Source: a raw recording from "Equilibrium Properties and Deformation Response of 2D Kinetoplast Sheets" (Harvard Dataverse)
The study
The authors purify kinetoplasts, the mitochondrial DNA of the trypanosomatid Crithidia fasciculata, each a sheet of thousands of interlocked DNA rings. They film them one at a time in microchannels, at equilibrium (ten recordings) or while an electric field drives one into a constriction (one recording), to study them as two-dimensional molecular sheets.

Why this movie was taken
It is one of the ten equilibrium recordings, not chosen for any event. The sample is cell-free. Grey is fluorescence of the DNA dye YOYO-1 (63x/1.4 oil objective; 0.5x TBE with beta-mercaptoethanol and polyvinylpyrrolidone). The channel is 2 µm deep, holding the sheet face-on to the camera; its walls are not visible. The loading voltage was off and no stimulus is recorded. Single panel, 16.3 x 10.7 µm, 0.0432 µm per pixel after 4x enlargement (raw 0.173), lightly smoothed, fixed contrast, no registration or bleach correction. 600 frames, 0.08 s apart, 0 to 47.92 s, the first part of a 100 s recording. Each frame averages 4 raw frames (50 frames/s according to the depositors; no timestamps), so faster motion is blurred. Temperature is unknown.

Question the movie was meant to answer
With no field applied, do the sheet's position, orientation, outline, size and brightness distribution change over time, and if so how?

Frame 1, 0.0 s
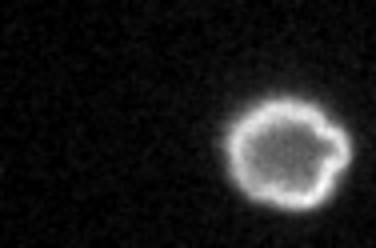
The object is a kinetoplast, the mitochondrial genome of *Crithidia fasciculata*, stripped of its cell. From other work, it is a chainmail of roughly 5,000 minicircles of about 2.5 kb, each linked to about three neighbours, plus a few dozen maxicircles. Maxicircles encode mitochondrial rRNAs and respiratory-chain proteins; minicircles encode guide RNAs that direct editing of maxicircle transcripts. In the cell, basic proteins pack this network into a disc about 1 µm wide, and topoisomerases unlink and relink rings during replication. Without proteins, the network opens into a larger, cup-like sheet, and with no topoisomerase present its linkage should stay fixed. With no field applied, thermal forces should drive any drifting, turning or flexing, opposed by the sheet's elasticity, fluid drag and channel confinement.

Here the sheet is open and spread, about 5 µm across, with a nearly round outline. YOYO-1 marks a continuous, uneven rim around a dimmer but clearly stained interior, so DNA spans the middle. The rim probably combines denser edge linkage with an upturned margin seen through more DNA. One side bulges outward between two inward kinks, perhaps a local fold or a weakly linked stretch of edge. Whether it persists will help distinguish a built-in feature from a passing fluctuation.

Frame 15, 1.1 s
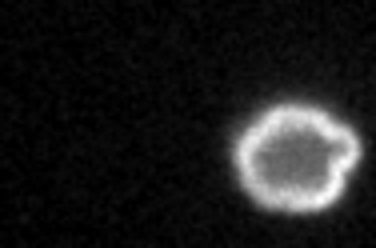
The kinetoplast jitters, turns and flexes while keeping its overall form, as expected of an elastic sheet driven by thermal collisions. It ends about 0.4 µm from where it began, arriving in uneven steps. That fits Brownian motion, though one second is too short to exclude a slow residual flow.

The outward bulge and its two flanking kinks stay on the same side throughout, while the bulge sharpens and rounds again within tenths of a second. The feature therefore outlasts the small fluctuations around it, which makes a passing ripple less likely. A built-in irregularity in edge linkage or a slowly relaxing fold both remain possible. Bulge, kinks and the blunt corner farther round all swing the same way by about 10 degrees, so the sheet has already turned as a unit.

Elsewhere the margin shifts between gently curved and flatter stretches, while overall size and the rim-to-interior YOYO-1 contrast stay much the same. The network shows no sign of unfolding, collapsing or losing DNA.

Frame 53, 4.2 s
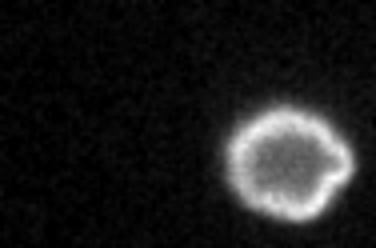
The kinetoplast turns back as a unit in the plane of the channel, undoing its first swing. The bulge, its two kinks and the blunt corner of the margin farther round all shift the same way by roughly 10 to 13 degrees, nearly all of it by about 2 s. A change in one stretch of edge would not carry the others along. A dimmer arc of the YOYO-1 rim, well beyond the blunt corner, turns with them, so this unevenness also belongs to the DNA. By my estimate, a freely diffusing disc this size in water would turn about 20 degrees in three seconds, so thermal rotation suffices.

The network shifts by only about 0.4 µm overall, hovering with small reversals before most of that movement comes in the last half second. This weakens the case for steady flow.

Bulge and kinks have travelled with the sheet, so they belong to the DNA rather than to a spot on the channel. The bulge sharpens to a point near 3.1 s and then rounds, and the kink on one flank ends shallower while its partner stays sharp. The edge is thus flexible around a persistent irregularity. YOYO-1 still shows a continuous rim and stained interior, with no sign of lost DNA.

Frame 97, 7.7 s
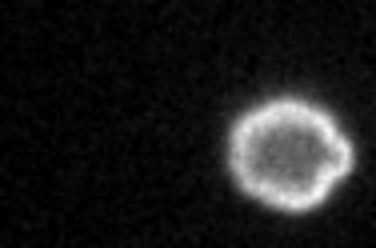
The kinetoplast flexes strongly and then recovers, suggesting an elastic sheet whose rings shift but stay linked. The kink on one side of the bulge is folded until about 5.0 s, then flattens until, near 6.5 s, the margin runs almost straight into the bulge and the network looks pear-shaped. At 6.6 to 7.0 s the same flank dents farther from the bulge, with YOYO-1 thickened there, so the inward bend has appeared at a second place along that margin. By 7.1 s the kink is re-forming in its old place, and by 7.7 s it is clear and the sheet is rounder again. The opposite kink persists throughout. Recovery at the same site strengthens the case for a built-in irregularity, although a long-lived fold could do the same.

During the pear-shaped phase, the YOYO-1 rim broadens along the flattened flank and the dim interior narrows. The upturned margin probably leans inward there, placing more DNA in the light path, and this largely reverses.

The sheet swings about 10 degrees between 5.3 and 6.6 s, then gives some of that back, as thermal rotation would. It wanders about 0.3 µm one way before doubling back past its start, as expected from Brownian motion rather than steady flow.

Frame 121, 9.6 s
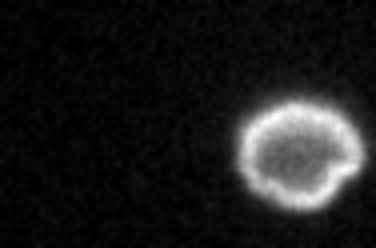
The kinetoplast is redistributing its edge curvature: one kink relaxes away while the margin bends in elsewhere. The kink that re-formed at 7.1 s straightens by 8.3 s, and by 9.6 s the margin there arches outward, so the former bulge has merged into the rounded edge. Its partner stays as a sharp notch. This makes that notch the better candidate for a built-in defect or locked fold, and the vanished kink more likely a soft fluctuation, though it could return.

Farther round, beyond the lobe next to the notch, a shallow hollow that was already in the opening outline deepens into a clear dent from about 8 s and is still there at 9.6 s. YOYO-1 brightens at the notch near 9.0 s, suggesting briefly overlapping DNA, and the rim opposite the dent broadens inward in the same period. Kink, dent and opposite margin thus change together, as they would if the cup-like sheet tipped or curled as a whole; separate local bends remain possible.

The sheet turns only about 5 degrees overall. It drifts about 0.4 µm, mostly after 8.3 s, within its earlier thermal wandering.

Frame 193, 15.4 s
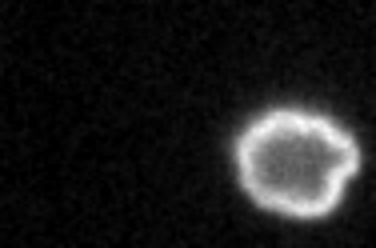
The kinetoplast returns to its two-kinked outline, which suggests that edge bending favours certain sites while the sheet flexes thermally. The kink that had vanished by 9.6 s starts to return as that margin straightens at 10.6 s. It is visible at 11.5 s, softens, then folds clearly from 13.8 to 14.8 s and flanks a blunter bulge at 15.4 s. Calling it merely a soft fluctuation now looks too simple: its depth fluctuates, but its location is remembered. While the kink is folded, the opposite notch shallows until it nearly opens, from about 14.2 to 15.1 s, and then re-forms in place by 15.2 s. A rigidly locked fold would not do that, so uneven linkage or a loosely held fold may bias this whole stretch of edge.

The margin beyond the kink bends in with it, from about 13.0 to 14.1 s, at the place that dented near 6.7 s. The dent beyond the neighbouring lobe is partly present near 11.4 and 12.5 s and smooth by 14.4 s. The broad YOYO-1 rim shifts toward that side at the same time, then narrows, probably as the upturned margin changes tilt.

The sheet hovers, moving about 0.4 µm mainly in the last second, and its bulge wavers without sustained rotation. This is consistent with Brownian motion.

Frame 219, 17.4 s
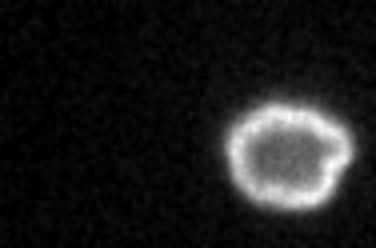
The kinetoplast's most persistent notch proves compliant again: it nearly opens, then re-forms where it was. It is sharp until 15.7 s, shallower at 16.1 s and clear at 16.4 s; from about 17.1 s the margin is almost straight with only a small step, and the notch is returning by 17.4 s. This adds to the case against a rigid locked fold, favouring a flexible edge with a built-in preference to bend there, perhaps from uneven ring linkage or a loosely held fold. The kink across the bulge stays shallow.

The far margin near the neighbouring lobe flattens, making the sheet look five-sided at 16.7 s, and its YOYO-1 rim ends broader, probably because that upturned edge leans inward. The lobe blunts while the notch direction wavers only about 5 to 8 degrees, so this is mostly bending rather than whole-sheet rotation.

The sheet ends about 0.4 µm away, after briefly reversing near 16.7 s, consistent with Brownian motion. Its overall size hardly changes.

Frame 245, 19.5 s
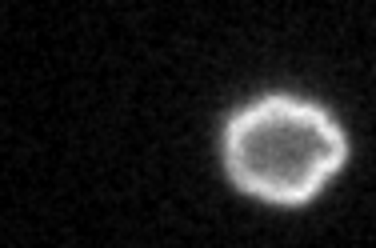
The kinetoplast bends inward again at a familiar second site, suggesting that the edge has more than one preferred place to flex. The dent beyond the lobe next to the notch folds in abruptly at 17.6 to 17.8 s, fades, and is gone by about 18.5 s. YOYO-1 thickens inward there as it forms, probably because buckled or tilted margin stacks more DNA in the light path. Its repeated return near the same place suggests some built-in bias there too, perhaps uneven linkage.

The persistent notch deepens about half a second later: it is softer near 17.8 to 18.0 s, sharpest and YOYO-1-bright at 18.2 s, and shallow by 18.8 to 19.5 s. The two sites therefore overlap without moving in lockstep, which allows either local thermal flexing or a shared bending of the whole sheet.

The margin opposite the lobe broadens inward near 18.2 to 18.5 s, then narrows and becomes pointed, which favours some whole-sheet tilt. The sheet turns about 10 degrees and shifts about 0.4 µm, again consistent with Brownian motion.

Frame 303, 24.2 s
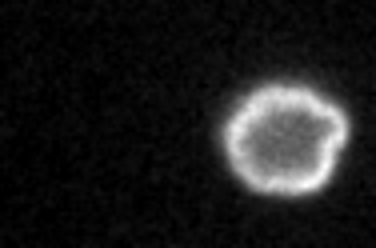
The kinetoplast makes its largest swing yet, carrying its marginal features with it. It first turns about 10 degrees one way, until 21.2 s, then swings back by nearly 30 degrees by 24.2 s. The persistent notch, the bulge, the blunt lobe, the dent beyond it and the corner on the far side all move together. Coordinated movement fits whole-sheet rotation better than separate edge bending, and its size is close to my earlier estimate for thermal turning.

The edge keeps flexing as it turns. The margin across the bulge, beyond the kink, buckles inward from 20.7 to 21.4 s, with YOYO-1 thickened there, at the place that also bent near 6.7 and 13.5 s. The dent beyond the lobe deepens moderately from about 21 s. The kink smooths into an arch by 22.6 s and is distinct again by 24.2 s, still flanking the bulge after the turn. That supports a bending preference carried by the DNA network, though not its molecular cause.

The sheet ends about 0.4 µm away, after an early reversal and with much of the movement in the last 0.8 s, consistent with Brownian motion. Its size and stained interior show no lasting change.

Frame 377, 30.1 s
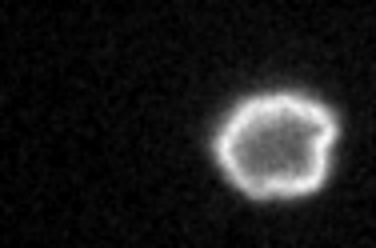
The kinetoplast keeps turning the same way for another three seconds, then settles, so a swing of about 45 degrees since 21.2 s ends near 27 s without growing into steady spinning. Notch, lobe, dent and far corner move together by about 15 degrees until 27.1 s and afterwards waver by 5 to 8 degrees, as expected of thermal rotation.

The kink across the bulge is clear at 25.1 s, deepest near 26.4 s and still visible at 27.1 s, then smooths into an arch by 29.1 s; at 30.1 s the margin runs almost straight into a pointed bulge. The notch, shallower and broader around 26.5 to 27.2 s, becomes well defined again. Beyond the lobe, the edge is rounded at 27.1 s, then dents inward from 28.1 s, with YOYO-1 thickened there, and the rim on the opposite margin broadens inward by 29 s. One bending site thus relaxes as others return, as at 8 to 9.6 s; the sheet may be tipping or curling as a whole, or sharing excess edge length between sites, though chance could still produce this.

The sheet ends only about 0.4 µm away after small reversals, without visible loss of DNA.

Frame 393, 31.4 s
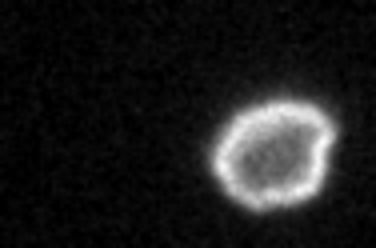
The kinetoplast's edge bends back toward familiar shapes while the sheet slants into an oval, still thermal flexing of an intact network. The persistent notch broadens and softens by 30.5 to 30.7 s, then sharpens in the same place by 31.1 s, again showing a compliant but remembered bending site. Across the bulge, the margin that ran nearly straight at 30.1 s rounds into an arch, so that kink remains relaxed. The dent beyond the lobe weakens near 30.5 s, then varies and ends shallow. It does not clearly alternate with the kink here, giving no added support to my idea that the two sites share excess edge length.

From about 31.0 s, the flank opposite the lobe flattens and its YOYO-1 rim spreads inward, shifting the dim interior toward the lobe side. That margin probably tilts over the sheet. Notch and far margin swing by under 10 degrees but the lobe hardly does, so deformation explains this at least as well as rotation. The sheet drifts about 0.4 µm, mostly after 30.5 s, within its earlier Brownian range.

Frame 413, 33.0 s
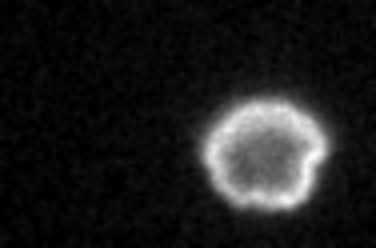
The kinetoplast turns again as a unit while its edge keeps bending at remembered sites. The persistent notch, the neighbouring lobe and the shallow dent beyond it all swing the same way by roughly 12 to 15 degrees, almost all between 31.3 and 32.2 s. Their shared movement points to thermal rotation of the sheet, although flexing blurs each landmark by a few degrees.

The slanted oval largely rounds up by 31.6 s, so that distortion was a brief elastic deformation. The notch softens a little around 31.9 s without opening, then is clear and YOYO-1-bright by 32.2 s and stays defined. It keeps its place between the bulge and the lobe while turning with them, again placing its bending preference in the DNA network. The dent varies, ending clearer at 33.0 s.

YOYO-1 remains broad along the margin opposite the dent, probably where the upturned edge leans inward. The network drifts about 0.4 µm with a reversal near 31.8 to 31.9 s, consistent with Brownian motion.

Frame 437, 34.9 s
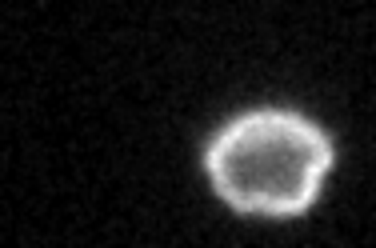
The kinetoplast flexes around two of its remembered bending sites with little net turn, so the rotation seen by 33.0 s has not continued. The persistent notch and the dent beyond the lobe both waver near 33.4 to 33.9 s and are well defined together at 34.2 to 34.6 s, so that the lobe between them stands out; by 34.9 s the notch is shallower while the dent remains. The kink on the other side of the bulge stays relaxed throughout. Notch and dent deep with the kink flat is the same combination as at 28 to 30 s, which supports a shared bending of the sheet or a trade of edge length between its two sides.

Across the sheet, a band of intermediate YOYO-1 signal spreads inward from the rim from about 33.9 s and remains, shortening the dim interior toward the lobe. Probably that upturned margin tilts farther over the interior, which could also press the near side into deeper folds; the outline flattens only slightly and its area hardly changes, so DNA loss or contraction is unlikely.

The network drifts about 0.4 µm, with a clear step between 33.3 and 33.6 s and small sideways reversals, consistent with Brownian motion.

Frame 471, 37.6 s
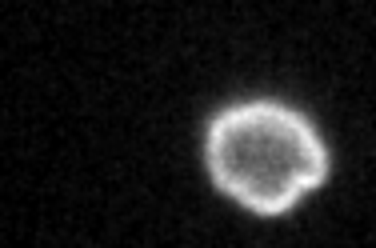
The kinetoplast makes another large turn, swinging as a unit while its edge goes on bending at the same remembered sites. The persistent notch, the neighbouring lobe and the dent beyond it all move the same way, by roughly 25 to 27 degrees, mostly between 35.8 and 37.1 s. This fits whole-sheet rotation and is close to my earlier thermal estimate, so no torque need be invoked.

The notch is shallower around 35.8 s, then sharpens and becomes YOYO-1-bright by 37.1 s. The dent is clear near 36.2 to 36.7 s, when the lobe narrows toward a point, and shallower by 37.6 s while the notch stays sharp. The two sites are thus only loosely linked from second to second, which leaves room for local flexing on top of any shared bending.

The inward-spread YOYO-1 band opposite the lobe narrows and the interior becomes rounder, probably because that margin tilts back outward. The sheet ends about 0.3 µm away after an early reversal, as in Brownian motion.

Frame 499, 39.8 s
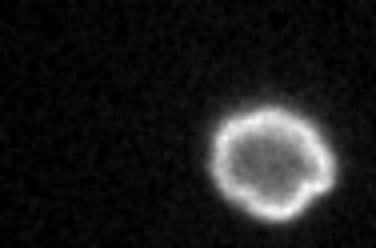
The kinetoplast stops turning and returns to bending at its familiar edge sites, so the large swing completed by 37.6 s was not the start of steady spinning; from about 39 s it turns back by several degrees. The persistent notch softens by 38.0 to 38.7 s, then re-sharpens from about 39.1 s.

At 38.2 to 38.3 s, the kink across the bulge buckles inward, with YOYO-1 brightened there, and pinches the bulge against the notch. It is smooth again by 38.5 s. The margin there can thus bend and recover in well under half a second, fast for such a large feature but plausible for a soft sheet driven thermally. Because this is the kink's remembered place, the event also supports a bending preference carried by the DNA.

Afterwards that flank stays nearly straight or only slightly hollow, so by 39.8 s the bulge is clearly notched on one side only.

The sheet drifts about 0.4 µm, mostly after 38.7 s, with its size and stained interior essentially unchanged.

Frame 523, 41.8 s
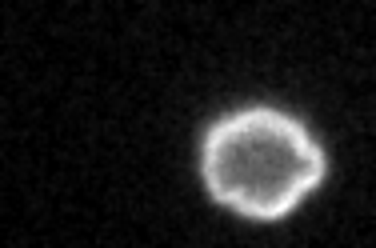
The kinetoplast buckles its edge sharply on the side across the bulge from the notch. At 40.7 to 40.9 s, a deep dent forms beyond the kink, with YOYO-1 concentrated where the margin probably folds over itself. The outline has closed by 41.1 s with the bright patch lingering, and both have gone by 41.4 s. The same stretch of margin bent more gently near 6.7, 13.5 and 21 s, so this is the strongest buckle yet at a remembered site rather than a new one. It adds a fourth place where linkage or folds may bias the edge to bend.

By 41.8 s, the margin instead dents beyond the lobe, near the familiar site there. The persistent notch is well folded at 40.5 to 40.8 s and nearly straightens at 41.8 s, while the kink across the bulge ends clearly folded. The buckle itself comes and goes without an obvious partner elsewhere, which suggests a local event.

The sheet reverses direction and ends roughly 0.5 µm away, with little clear rotation, consistent with Brownian motion. Its stained interior remains intact.

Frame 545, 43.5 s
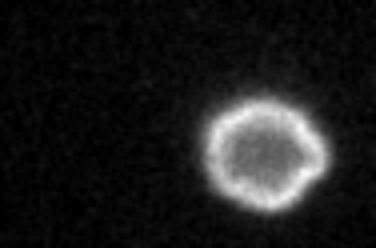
The kinetoplast keeps its orientation while thermal flexing passes through its remembered bending sites on partly different schedules. The nearly straight notch sharpens briefly at 41.9 to 42.0 s, and by 42.3 s both it and the kink across the bulge have shallowed, the kink opening into a smooth arch. The notch deepens again from 42.6 to 43.1 s and is YOYO-1-bright by then, probably because margin overlaps there. By 43.0 to 43.2 s the kink has also hollowed again, pinching the bulge from both sides, and by 43.5 s both are shallow. The two flanks can therefore bend separately or together, so on this timescale neither simple trading of edge length nor a fixed joint mode is enough.

The dent beyond the lobe mostly smooths out, though YOYO-1 stays slightly thickened inside it. The margin opposite the lobe broadens inward around 42.1 to 42.6 s, then narrows, suggesting a brief tilt.

The sheet drifts about 0.4 µm, mostly after 42.3 s, consistent with Brownian motion. Its size and stained interior hold, as expected if its links remain intact.

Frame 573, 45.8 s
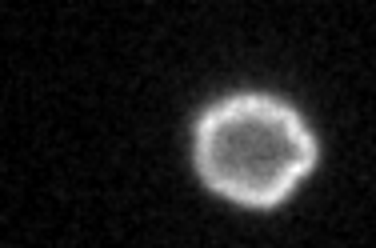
The kinetoplast's edge keeps flexing thermally, and the kink across the bulge again vanishes and returns at its familiar place. A hollow there sharpens the bulge from 43.9 s and is clearest near 44.1 s. The margin beyond it dips in briefly at 44.2 s, then this whole flank fills into a rounded or nearly straight edge by 44.6 to 45.0 s, before the kink folds in again by 45.8 s. The persistent notch follows a different schedule: it stays shallow for most of this time and folds clearly only near 45.6 s. YOYO-1 nevertheless stays bright at the notch even when its outline is nearly straight. Extra DNA may therefore remain there as denser linkage or a tucked edge, rather than accumulating only when the margin dents.

Beyond the lobe the margin stays flattened without a sharp dent. Notch and lobe waver by under 10 degrees, with no sustained turn. The sheet hovers, then makes most of its roughly 0.5 µm shift after 45.4 s, an uneven movement consistent with Brownian motion. Its size and stained interior hold.

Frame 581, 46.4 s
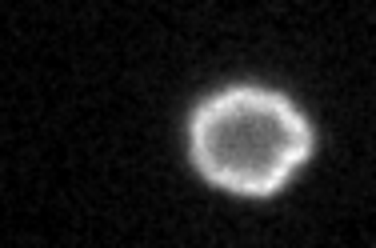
The kinetoplast's edge relaxes on one side of the bulge while the other side stays bent, so the two flanks again flex separately. The kink across the bulge, clearly folded at 45.8 s, is already nearly straight by 46.0 s. It returns faintly around 46.1 to 46.2 s, then opens into a rounded arch by 46.4 s, so the bulge merges into the margin. Such quick, reversible bending is what thermal forces should produce in a soft, drag-damped DNA sheet.

The persistent notch varies in depth, most distinct at 46.1 s and still present at the end. YOYO-1 stays concentrated there throughout, including when the outline is shallow, which supports extra DNA residing at that site, as denser linkage or a tucked edge; the movie cannot separate these.

Beyond the lobe the margin stays flattened. The sheet drifts about 0.4 to 0.5 µm, rather evenly this time but too briefly to imply flow, with little net turn. Its size and stained interior hold.

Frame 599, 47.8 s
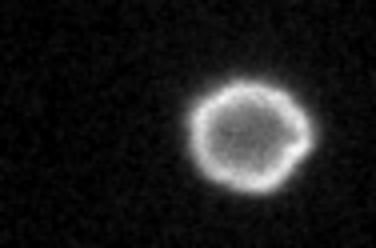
The kinetoplast ends the movie still flexing thermally at its remembered sites. The persistent notch stays shallow, no more than a small step at 47.1 s. The kink across the bulge, flat at 47.0 s, returns as a slight hollow at 47.4 s, making the bulge pointed, then rounds out. At 47.8 s a YOYO-1-bright spur projects inward at the notch although the outer margin is almost straight. That slightly favours a tucked edge over denser linkage alone, without settling it. Notch, lobe and dent all keep their directions to within about 5 degrees, so the sheet hardly turns here.

The sheet drifts about 0.5 µm by 47.1 s, then doubles back to end about 0.2 µm from its start, again arguing against steady flow. Across the recording, position, orientation and outline fluctuate, while projected area and total YOYO-1 signal stay constant to about 1% and the rim-and-interior pattern persists, as expected of a soft, permanently linked DNA sheet near equilibrium.

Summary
A kinetoplast is the mitochondrial genome of *Crithidia*, thousands of DNA rings linked like chainmail. Without cellular proteins or topoisomerases, the rings can shift and bend while their linkage should stay fixed. Thermal collisions drive the motion, against elasticity, drag and confinement. YOYO-1 shows a bright rim around a stained interior throughout.

The sheet wanders with reversals, ending about 1.8 µm from its start. It turns both ways, most clearly by about 45 degrees from 21.2 to 27.1 s and by about 50 degrees back from 31.3 to 38.2 s, carrying all its edge landmarks along. Its margin flexes continually. The persistent notch nearly opens around 14.5 and 17.2 s and re-forms in place each time. The kink across the bulge vanishes by 9.6 s and is visible again by 11.5 s, a dent beyond the neighbouring lobe deepens and shallows, and a fourth site beyond the kink bends in repeatedly, most sharply at 40.8 s, closing within about 0.3 s. The network shows no visible tearing, collapse or unfolding.

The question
For this one sheet, position, orientation and outline fluctuate, while size, total brightness and the main brightness pattern do not change lastingly.

Position: the mean squared displacement grows in proportion to time, giving a diffusion coefficient of about 0.014 to 0.020 µm²/s from 0.3 to 16 s. Steady flow would make this apparent value climb with time, as it does for a companion sheet that drifted 17 µm; here it does not. A free disc this size in water should diffuse roughly ten times faster, so channel drag probably slows it. Orientation: it wanders over about 50 degrees, with typical turns of 12 degrees in 3 s, and ends near its starting angle. Outline: about 90% of the departure from roundness is fixed in the sheet's own frame, and thermal fluctuations supply the rest. Size: projected area stays at 22.3 µm², constant to 1%, about 5.3 µm across. Brightness: total YOYO-1 varies by only 0.6%, with no measurable bleaching or DNA loss. One arc of the rim, about 60 degrees wide, stays about a fifth dimmer and turns with the sheet; elsewhere YOYO-1 shifts locally at dents and broadened margins.

These fluctuations fit thermal equilibrium but do not prove it. Height and the fastest motions remain unresolved.

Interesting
1. The notch and the dim rim arc are carried by the DNA, and both persist for all 48 s. A second sheet in the same dataset also keeps one deep notch and a dim arc. Uneven ring linkage or a tucked edge could cause them; the YOYO-1-bright spur at the notch at 47.8 s slightly favours tucking. I am confident of their persistence, not their cause. Fast three-dimensional imaging, then atomic force microscopy of the same sheet, could separate the causes.

2. The edge sites are partly coupled. When the margin opposite the lobe broadens inward, as near 9, 29 and 35 s, the dent and notch deepen and the kink flattens (correlations of about 0.7, 0.4 and -0.7, similar in each third of the movie), while the margin on the lobe side narrows. The cup probably tips or curls as a whole, with faster local buckles on top. Confident of the coupling, not of whether it is true bending or the projection of a tilting cup. Three-dimensional imaging of many sheets would tell; changing solvent viscosity should rescale both motions.

3. The rim stays brighter than the interior through every deformation. In atomic force microscopy of dried *C. fasciculata* networks, DNA piles higher at the periphery than in the middle [PMC6029474], and maxicircles are enriched at the edge, where simulations suggest they act like an elastic band that makes the sheet cup-shaped [PMC12604670]. Both extra edge DNA and an upturned margin may therefore contribute. The pattern is certain; the balance is not. Imaging networks whose maxicircles have been cut out with PstI, an established treatment [PMC7810991], would test the maxicircle part.

